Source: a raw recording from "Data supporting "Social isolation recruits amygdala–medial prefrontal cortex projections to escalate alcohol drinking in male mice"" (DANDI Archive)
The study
The authors image neurons of the basolateral amygdala or medial prefrontal cortex in male mice, before or during social isolation, and ask how isolation and the amygdala-prefrontal pathway affect alcohol drinking and neural responses to alcohol and social contact.

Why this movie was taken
It is one of many sessions of a cued two-bottle task, here 10% sucrose versus water, before isolation, without optogenetic stimulation in this trial. Mouse Cohort13b-M3-1 moves freely; prelimbic cortex is filmed by one-photon miniscope through a GRIN lens. GCaMP7f brightens when a neuron is active. Left: background-filtered fluorescence, fixed contrast. Right: each pixel minus its 25th percentile in this clip (a difference, not dF/F). The clip runs 0 to 59.7 s in 200 frames, about 0.3 s apart, each averaging 3 raw frames, so brief events are blurred. Cue light at 9.8 s (trial 3 of 30), signalling about a minute of access to both bottles. Sucrose licks: 13.1-29.5, 31.9 and 34.6-38.8 s; water licks: 54.4-55.7 s. The animal is not shown. Motion and bleaching were not corrected; scale is not recorded; the picture may be rotated or mirrored. The clip was not chosen for its content.

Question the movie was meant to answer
Does activity of prelimbic neurons change around the cue and licking, and in which cells?

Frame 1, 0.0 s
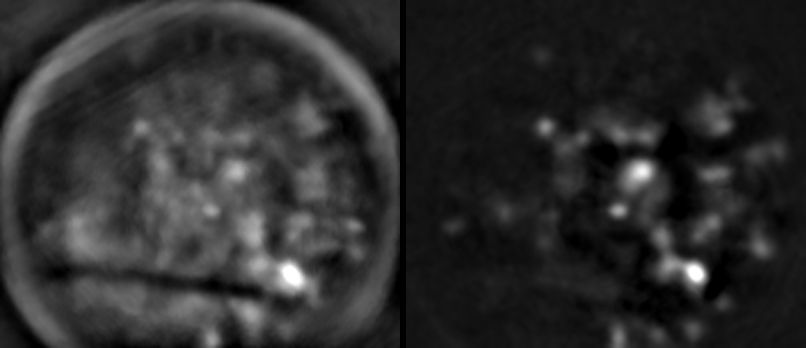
Prelimbic neurons are already active nearly 10 s before the cue, so the cue will arrive on top of ongoing cortical firing. The GRIN lens, its rim framing the tissue, looks into a medial prefrontal network in which, as known from other work, pyramidal cells and local interneurons combine input from the amygdala, thalamus and hippocampus, and project to striatum and amygdala to help guide reward seeking. When a neuron spikes, voltage-gated channels admit calcium, which binds GCaMP7f and brightens it; the signal outlasts the spikes as calcium is pumped out, so it reports recent firing.

The strongest signal comes from a compact cell body near one end of a dark strip, probably a blood vessel whose haemoglobin absorbs light. A second bright cell and a smaller neighbour lie nearer the lens centre, and weaker sources are scattered around them, all above their own low level for this clip. Much of the remaining tissue sits near its low level, so activity is sparse and uneven; the diffuse patches may be out-of-focus cells or neuropil. One frame cannot tell rising from decaying calcium. The test is whether particular cells change with the cue, sucrose licking or water licking, beyond this spontaneous or behaviour-related background.

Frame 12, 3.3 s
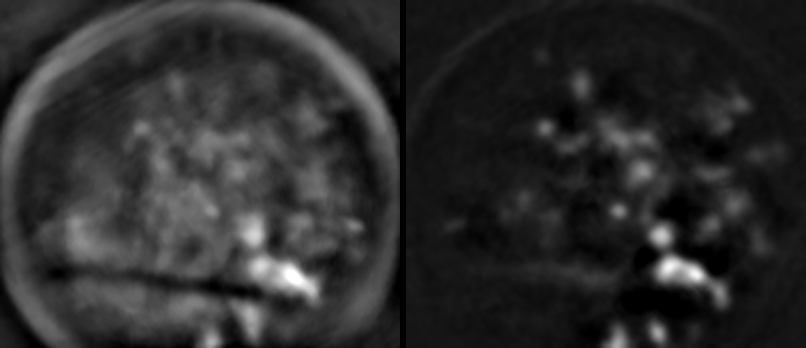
Activity is passing from one set of prelimbic neurons to another, still more than 6 s before the cue. The bright cell near the lens centre fades steadily over the 3 s, with a time constant near 5 s, so it was caught on the falling side of a calcium transient. GCaMP7f usually decays faster than this after a few spikes, so either its firing tapered off or calcium clears unusually slowly in these cells; the fade alone cannot say which.

Meanwhile a round cell near the vessel end brightens gradually, and a source on the far side of the brightest cell emerges by about 1.2 s. The brightest cell's inner neighbour climbs mainly after 2.1 s and now rivals it, and a source across the vessel rises too. A separate cell farther from the vessel appears only at 3.3 s. Such staggered, opposite changes fit cell-specific firing better than tissue movement, although a faint rim and vessel outline suggest slight motion. Shared input or local excitation could recruit the cluster, but scattered light may exaggerate its unity. The darkening around it is probably from background filtering, not evidence of inhibition.

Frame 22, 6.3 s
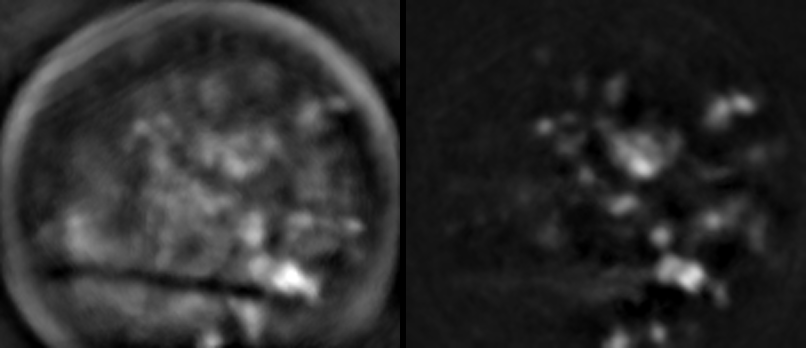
Prelimbic activity is shifting from part of the cluster by the vessel toward neurons elsewhere in the field, still 3.5 s before the cue. The inner neighbour of the brightest cell and the round cell beside it both fade from about 4.2 s, so their firing has probably dropped. The brightest cell fades less and again outshines that neighbour, while another source on its vessel side brightens from about 4.2 to 6.3 s, so the cluster contains cells with separate firing. As the cluster changes, its dark surround weakens too, supporting a filtering origin.

Nearer the lens centre, the bright cell that had been fading since the start fires again: its signal turns upward at about 5.1 s and by 6.3 s has regained most of what it lost. It stands out at the edge of a broad patch that brightens over the same period, probably out-of-focus neurons or active neuropil. Two adjacent sources near the lens margin climb nearly together, the inner one slightly first, perhaps through shared input, while another cell peaks near 4.8 s and then eases. Movement stays well below a cell's width, so it explains little of this. Ramps this slow suggest sustained firing, linked to unseen behaviour or internal state rather than the cue light.

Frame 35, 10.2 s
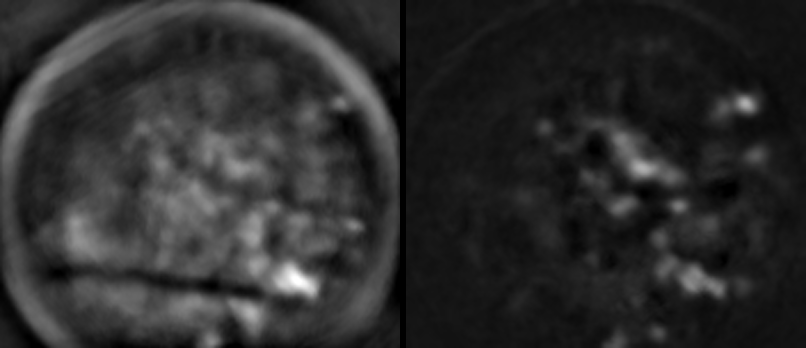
The cue light has been on for only about 0.4 s, and prelimbic neurons show no clear joint response, but a few single cells step up with it. A source between the lens centre and the margin and two across the vessel are quiet until about 9.6 s and then rise together from 9.9 to 10.2 s. They are still faint, and one trial cannot exclude coincidence, yet this is the timing expected of a cue response; movement is too small to explain steps in separate places.

Most of the active set was already changing and quietening before the light. The brightest cell and its inner neighbour keep fading, as does the round cell beside them. Nearer the lens centre, the broad patch shrinks to a narrow band from about 7.5 s and the reactivated cell dims. In the pair near the lens margin, the inner source fades while the outer one fires again from about 8.1 s, peaking at 9.9 s.

Other rises begin too early to be credited to the light: a small source between the centre and the vessel cluster appears by 9.0 s and peaks near 9.6 s, and a neighbour of the reactivated cell and the source beyond the brightest cell are both clear by 9.6 s.

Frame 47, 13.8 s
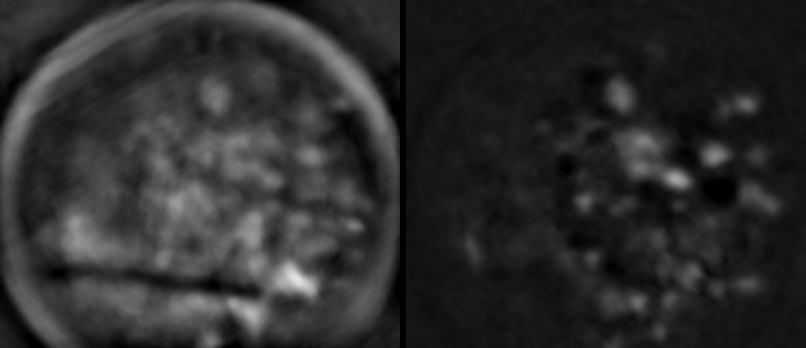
Prelimbic neurons now respond one by one rather than together, as the mouse goes from cue to first sucrose lick at 13.1 s. The sources that stepped up with the light keep climbing at first: the one between centre and margin levels off near 11.4 s, and those beside and across the vessel peak near 11.7 to 12 s and then fade, a brief response that fits the cue or the start of approach, with vessel motion near 11.7 s adding to the peak.

A second wave begins about half a second before the first lick. A round cell on the side of the field away from the vessel, only faintly raised since 10.5 s, climbs from about 12.6 s; the cell between centre and margin resumes its rise at the same time, and a source nearer the margin emerges. Starting before the tongue reaches sucrose, they fit approach or reward expectation better than taste, though they keep rising once licking starts and one trial cannot exclude spontaneous firing. The neighbour of the cell reactivated near the lens centre had been climbing since before the cue and now outshines it. Meanwhile the vessel cluster and the outer marginal cell fade. The deepening dark spot between active cells is probably again partly filtering, so it does not establish inhibition.

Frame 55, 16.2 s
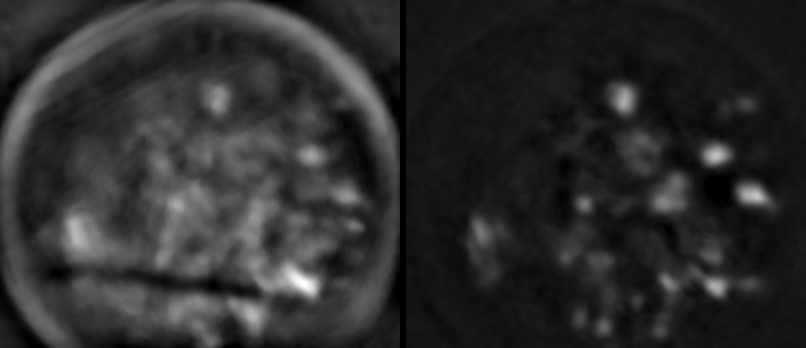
Prelimbic recruitment builds in a second step as the mouse keeps licking sucrose, about 2 s into the bout. Within less than a second of each other, around 14.5 to 15 s, three separate neurons brighten steeply: the source nearer the margin, a source beside the fading neighbour of the earlier central cell, and, in the vessel cluster, the cell on the far side of the one that was brightest at the start. That lag suits taste, reward or sustained licking better than the cue, and onsets so close in time across the field suggest shared input, although spontaneous firing could still explain them.

The cell between centre and margin and the round cell away from the vessel brighten further to about 16 s, so their firing continues well into drinking. The central cell's neighbour fades after 14.1 s and the broad patch dims with it while the new source right beside them rises, evidence that adjacent neurons fire independently. A small cell nearer the centre peaks around 15 s and then eases. Tissue near the vessel's other end slowly brightens too; thin paired edges in the cluster suggest that slight motion contributes there.

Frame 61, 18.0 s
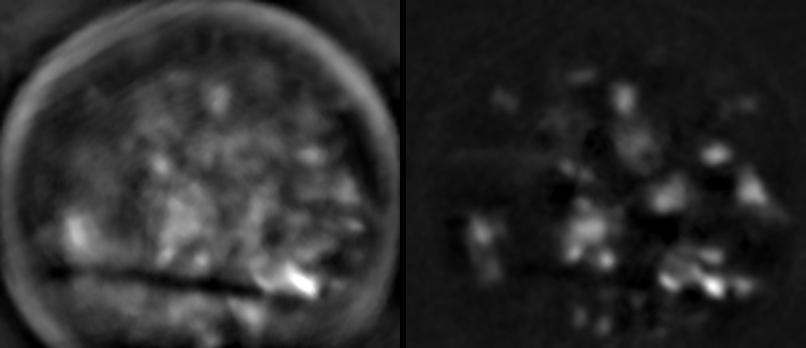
Prelimbic activity is spreading into a local group of cells about 3 to 5 s into the sucrose bout, while neurons engaged nearer its start wind down. Between the lens centre and the vessel, a broad patch brightens steadily from about 16.2 s, and two compact sources on its vessel side sharpen alongside it, both already climbing when the patch's main rise began. They are probably individual somata among out-of-focus cells or neuropil. The vessel cluster strengthens over the same period, now led by the cell on the far side of the one that dominated before the cue, which recovers only partly. The shared timing suggests common input during drinking, perhaps related to taste or reward, but scattered light could make separate cells appear joined. In rats too, licking activates many prelimbic neurons (PMC3622888).

The cell between centre and margin and the round cell away from the vessel both fade, so their firing has dropped although licking continues. They therefore do not simply follow licking. The source nearer the margin also dims while a second source right beside it switches on, so activity there passes between neighbouring cells; the vessel stays nearly still, so movement alone poorly explains either change.

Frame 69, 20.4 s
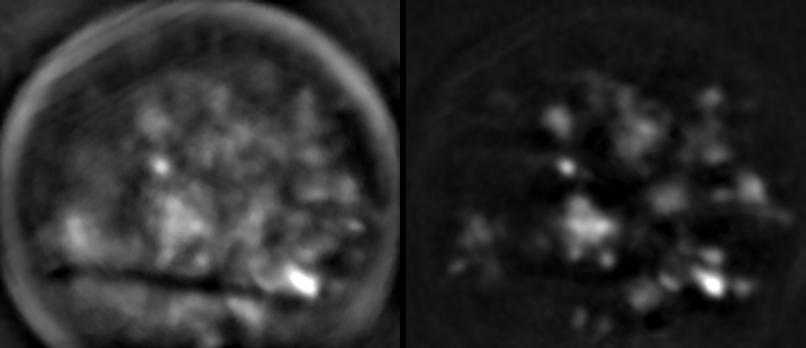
Prelimbic activity keeps changing membership 5 to 7 s into continuous sucrose licking, so no single ensemble fires throughout drinking. The broad patch between the lens centre and the vessel brightens further; its core levels off at about 19.2 s while one side is still climbing, and the two compact sources on its vessel side fade. Although they sharpened with the patch earlier, the cells there now separate, which argues against one shared drive or scattered light explaining them all.

On the patch's other side, a compact cell that was already rising keeps climbing through the interval, and a rounder source beyond it is clear by 18.9 s and strengthens, probably through sustained firing in both. Another source appears across the vessel after 19.2 s. In the vessel cluster, the far-side cell that now leads it stays strong while the innermost source and the haze between them dim; tissue near the vessel's other end also fades. The faint rim suggests slight motion, but opposite changes in nearby cells favour a real turnover. With licking ongoing throughout, taste, reward signals or unseen movement could each contribute.

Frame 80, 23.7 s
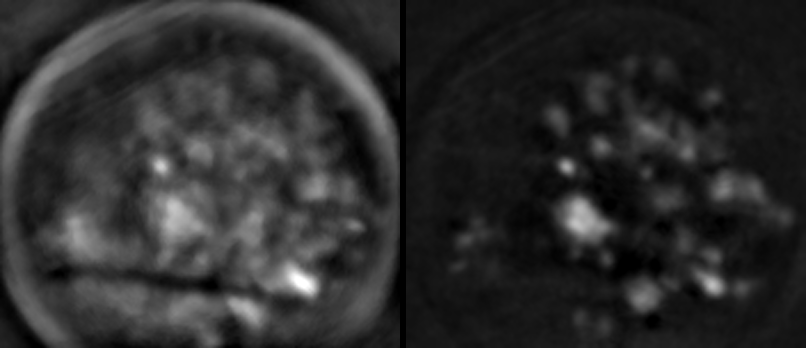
Prelimbic recruitment slackens 7 to 11 s into continuous sucrose licking, as strongly active cells wind down and only a few new ones join. The vessel cluster's leading far-side cell dims from about 22 s, and the round source beyond the compact cell fades too. The compact cell itself holds until about 21.5 s, then eases slightly. Within the broad patch, the side toward the lens margin fades while the opposite side brightens strongly until about 22 s, so it probably contains several neurons with separate firing.

New cells are recruited meanwhile. One beside the compact cell rises from about 21 s and persists; another, farther toward the margin, peaks around 22.2 to 22.5 s and then weakens. A source near the margin climbs slowly at first and more steeply from about 22 s, and the one across the vessel stays active. Bleaching or slight defocus could contribute to the shared dimming, but not readily to these staggered rises. Adaptation to continued taste or changing reward value is possible, though one bout cannot show it.

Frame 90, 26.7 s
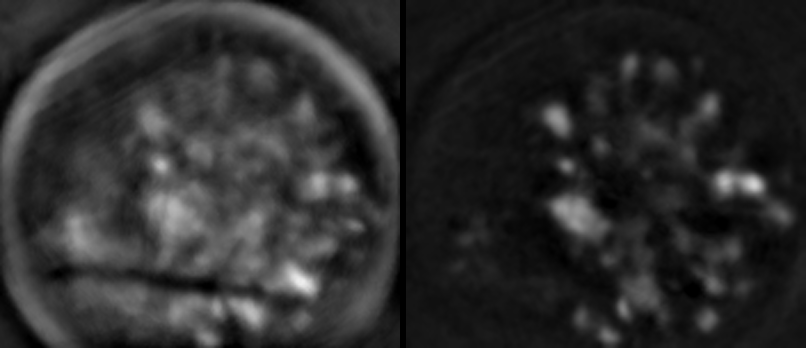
Prelimbic firing is moving outward as the mouse nears 14 s of nearly unbroken sucrose licking: cells around the lens centre wind down while several toward the margin ramp up. The adjacent pair near the margin strengthens throughout, the outer source climbing almost linearly from about 24 s, and now gives the strongest rise above its own low level. The round source beyond the compact cell, which had been fading, fires again from about 24.3 s, so the same neuron is active twice within one bout. Another on the far side of the field emerges mainly after 26 s.

Meanwhile the compact cell, its recruited neighbour and the vessel cluster fade. The broad patch loses its concentrated peak as its outer side gains, again suggesting separate neurons inside it. Across the vessel, the earlier source dims while smaller ones beside it appear, so turnover is local too. Slight motion may reshape the patch, but the vessel holds still. These ramps could reflect late-bout reward value, satiety or unseen movement; licking continues to 29.5 s, so they are not responses to its end.

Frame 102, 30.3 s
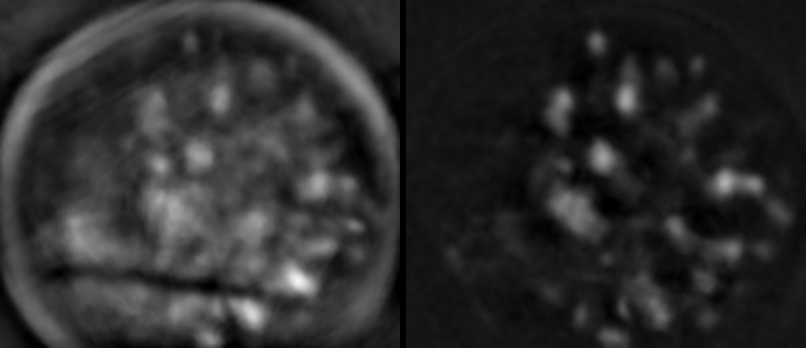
Prelimbic activity is turning over around the end of the long sucrose bout, whose last lick is at 29.5 s, and three separate neurons are recruited almost in unison beforehand. From about 28.2 to 28.5 s a cell near the lens centre, a spot adjoining an established source farther out, and the round cell away from the vessel all rise steeply. The round cell is the one that climbed around the first sucrose lick and then fell silent while drinking went on, so it is active near both edges of the bout. The central cell lies beside, and partly overlaps, the one recruited earlier next to the compact cell, which also brightens.

A fourth cell, close to the lens rim, starts at 29.1 to 29.4 s, just before or with the last lick. None of these onsets can be a reaction to licking having stopped; slowing licks, a decision to disengage or unseen movement are likelier. A source near the vessel's far end begins only around 30 s, so its timing does fit bout offset.

The outer cell of the marginal pair dims throughout, its late-bout ramp having ended, while its inner partner dips and recovers. The broad patch only eases. The vessel barely shifts, so motion explains little.

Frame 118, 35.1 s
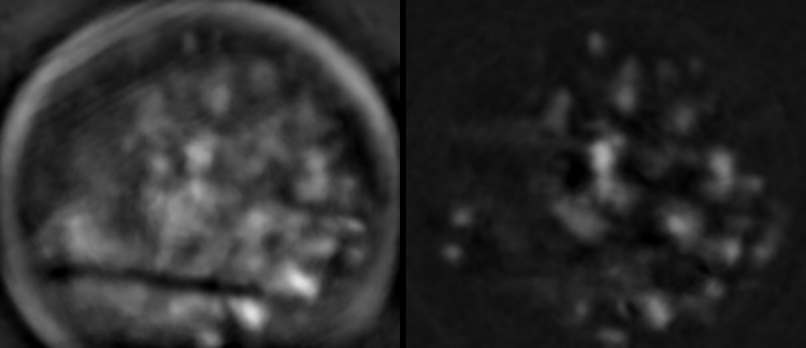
Prelimbic activity quietens while the mouse pauses from sucrose, then surges as licking resumes at 34.6 s. The cells recruited around the end of the long bout wind down: the round cell away from the vessel dims from about 31 s, and the one near the lens centre peaks around 32 s and fades until 34.2 s, as does the broad patch. The isolated lick at 31.9 s brings no clear joint response.

The first neuron to change is a previously quiet one between the central cells and the patch, which rises from about 33.5 s, a full second before the lick; it fits approach or expectation rather than taste. Around 34.2 to 34.8 s many others start together: the central cell first recruited during the long bout, several cells toward the margin, and a second source near the vessel's far end. By 35.1 s about 16% of the active tissue is brightening at once, more than twice the clip's average. Slight motion accompanies the restart, but the rises continue after it.

Other cells follow their own timing. One near the vessel's far end climbs from about 30 s to a peak near 32.4 s during the pause, then fades, and another between centre and margin rises until about 32 s and holds, so licking alone cannot explain them.

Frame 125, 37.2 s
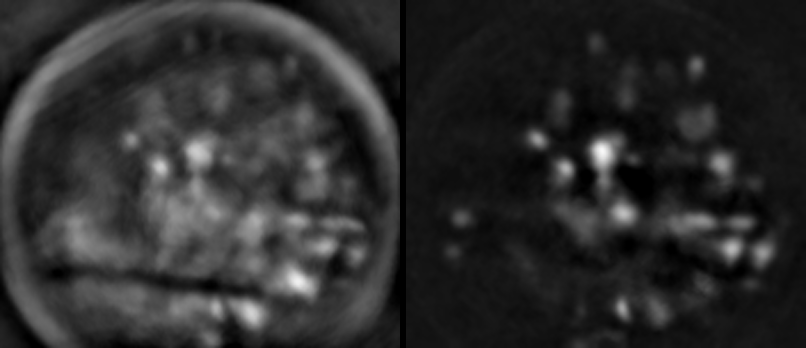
The renewed sucrose bout recruits the broadest set of prelimbic neurons so far, starting with the first licks at 34.6 s and continuing for about 2 s. The central cell climbs steadily, so its firing is probably sustained rather than a single burst at lick onset. Two compact cells on its side away from the margin follow: the farther rises from about 35.4 s, the nearer from about 36.0 s. The nearer is the compact cell that climbed 4 to 8 s into the long bout, so it is recruited again, and sooner. A compact cell sharpens beside the broad patch from about 35.4 s, while the patch fades and the cell that rose before the restart peaks near 35.7 s and declines. A cell across the vessel and another near the rim also join by 36.6 s.

This cluster of onsets suggests shared input from taste, reward or ongoing licking, consistent with rats, where licking activates many prelimbic neurons (PMC3622888), though behaviour unseen here could do the same. Toward the margin, sources brighten and merge into elongated bands, where slight motion may contribute. Both cells near the vessel's far end dim by 37.2 s, so the recruitment is selective rather than a field-wide brightening.

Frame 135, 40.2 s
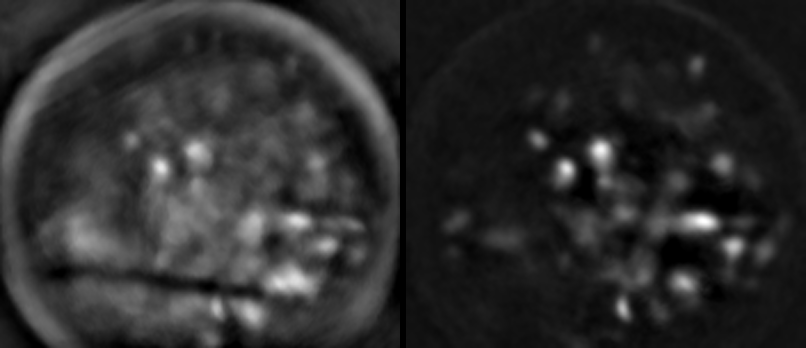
Prelimbic recruitment stops as the second sucrose bout ends at 38.8 s: several neurons that had built up during licking turn over almost together. The central cell, its nearer compact partner, a cell toward the margin and one across the vessel all peak between about 38.4 and 39.3 s and then begin to fall. This fits a drive that lasts as long as licking does; their lingering signal needs only slowly clearing calcium, not continued firing. The compact cell beside the broad patch instead fades from about 37.5 s, before licking stops, so not all cells recruited at bout onset behave alike.

Two sources take the opposite course. In the vessel cluster, the source on the vessel side of the cell that was brightest at the start, last prominent near 6 s, reappears by 39.3 s and climbs through 40.2 s. An elongated source toward the margin climbs through licking, pauses as it ends, and steps up again after 39.6 s. Both rises fit bout offset, perhaps disengagement or reward evaluation, but unseen movement could drive them equally well. The rim grows more visible, so slight motion may sharpen these changes, though other bright cells stay in place.

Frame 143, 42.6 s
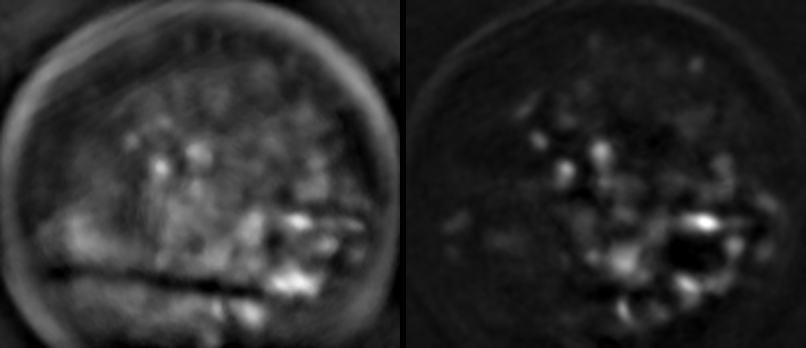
Prelimbic activity moves toward the vessel 2 to 4 s after the last lick of the second sucrose bout, as the signal of cells that fired through it clears. The central cell and its nearer compact partner fade gradually throughout, as expected if firing dropped when licking ended and calcium is being cleared slowly. Two sources toward the margin dim as well, but the elongated one holds, so its rise after licking has become sustained activity, and a cell beside it begins to climb from about 41.4 s.

Between the lens centre and the vessel, next to where the broad patch had been, a neuron that was quiet all through drinking switches on. A small source beside it is clear by 40.5 s, diffuse signal follows by 41.4 s, and a compact focus strengthens by 42.3 s, probably a soma among out-of-focus neighbours or neuropil. Its lag makes a direct response to the last lick less likely than unseen movement, post-consumption processing or spontaneous firing. The recruited source in the vessel cluster peaks near 41 s, then eases; the rim's reappearance suggests slight motion contributes to the thin arc beside it.

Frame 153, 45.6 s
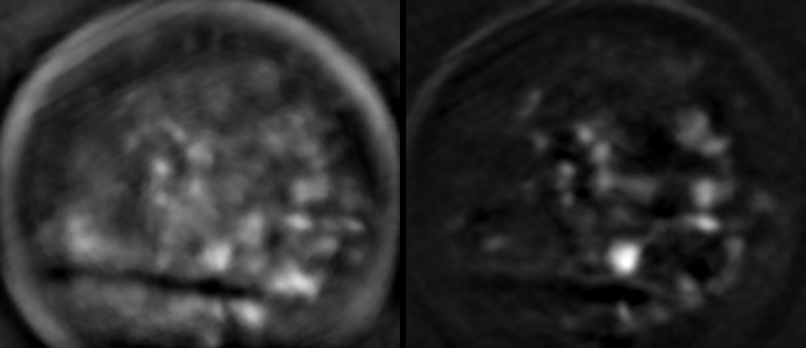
Prelimbic activity concentrates in one neuron between the lens centre and the vessel, 4 to 7 s after the last sucrose lick. The focus recruited there earlier brightens steeply until about 44.1 s, then more slowly, and becomes a compact, rounded source as the haze around it fades. This supports a single in-focus soma whose continued firing is probably still adding calcium.

The elongated source toward the margin now declines, so its post-lick activity is winding down. The cell right beside it, on the side away from the vessel, keeps the climb it began before 42.6 s, and a broader patch farther out rises from about 43 s; their opposite course suggests separate neurons. The central cell and its compact partner keep fading, while a small source next to them emerges from about 44 s.

These rises precede water licking by about 9 s, so unseen exploration, changing internal state or spontaneous firing is likelier than taste. At 45.6 s, brain motion darkens the vessel and sharpens the rim, making the vessel cluster's final dimming less certain, but the main rises began earlier.

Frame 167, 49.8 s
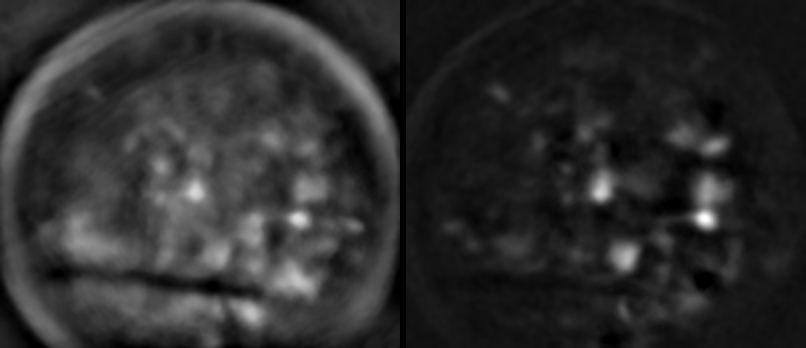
Prelimbic activity passes from the neuron near the vessel to two others that start together, more than 7 s before the first water lick. The vessel-side neuron dims gradually from about 46.2 s while keeping its rounded outline, so its firing has probably dropped while calcium is cleared.

Toward the margin, the elongated source reverses its earlier decline: it brightens from about 46.5 s, becomes compact and finishes among the strongest signals. This could be renewed firing or an adjacent soma taking over. Near the lens centre, a compact cell rises from about 46.8 s, nearly in step with it, while the small sources and haze beside it weaken. This is the neuron that had risen about a second before sucrose licking resumed at 34.6 s, now active with no lick near. The cell beside the marginal source peaks around 47.7 s and then fades, supporting separate neurons. Farther toward the margin, one cell strengthens as the broader patch next to it dims.

These ramps last over a second in places that stay fixed, so slight motion around 49.2 s explains little. Approach to a bottle is possible, but unseen movement or spontaneous firing fits equally well.

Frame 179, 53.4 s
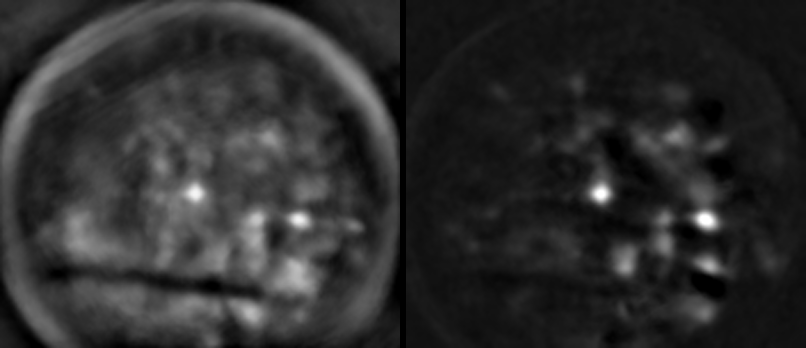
Two prelimbic neurons regain activity as the first water lick at 54.4 s approaches, while several others change in turn. The compact cell near the lens centre eases until about 51.9 s, then climbs steeply from 52.2 s to become one of the strongest sources by 53.4 s. The compact source toward the margin peaks near 50.7 s, dips, and rebrightens from about 52.5 s, so the two again rise nearly together. Renewed firing about 2 s before licking could accompany approach to or expectation of water, but cannot be a response to its taste. The central cell also rose just before sucrose licking resumed, so it may relate to approaching either bottle; unseen movement or spontaneous firing fits too.

Between that marginal source and the vessel-side neuron, the round cell active in the first seconds fires again, peaking at about 51.3 s, while a smaller neighbour emerges by 52.2 s and persists, suggesting separate neurons. Away from the vessel, a source in the region of the early broad patch strengthens to 53.4 s. The vessel-side neuron and the patch beside the marginal source keep dimming. At the edge of the vessel cluster, a source brightens smoothly from about 50 to 52.5 s, which fits a neuron firing; its bright and dark edges suggest slight motion adds to its outline.

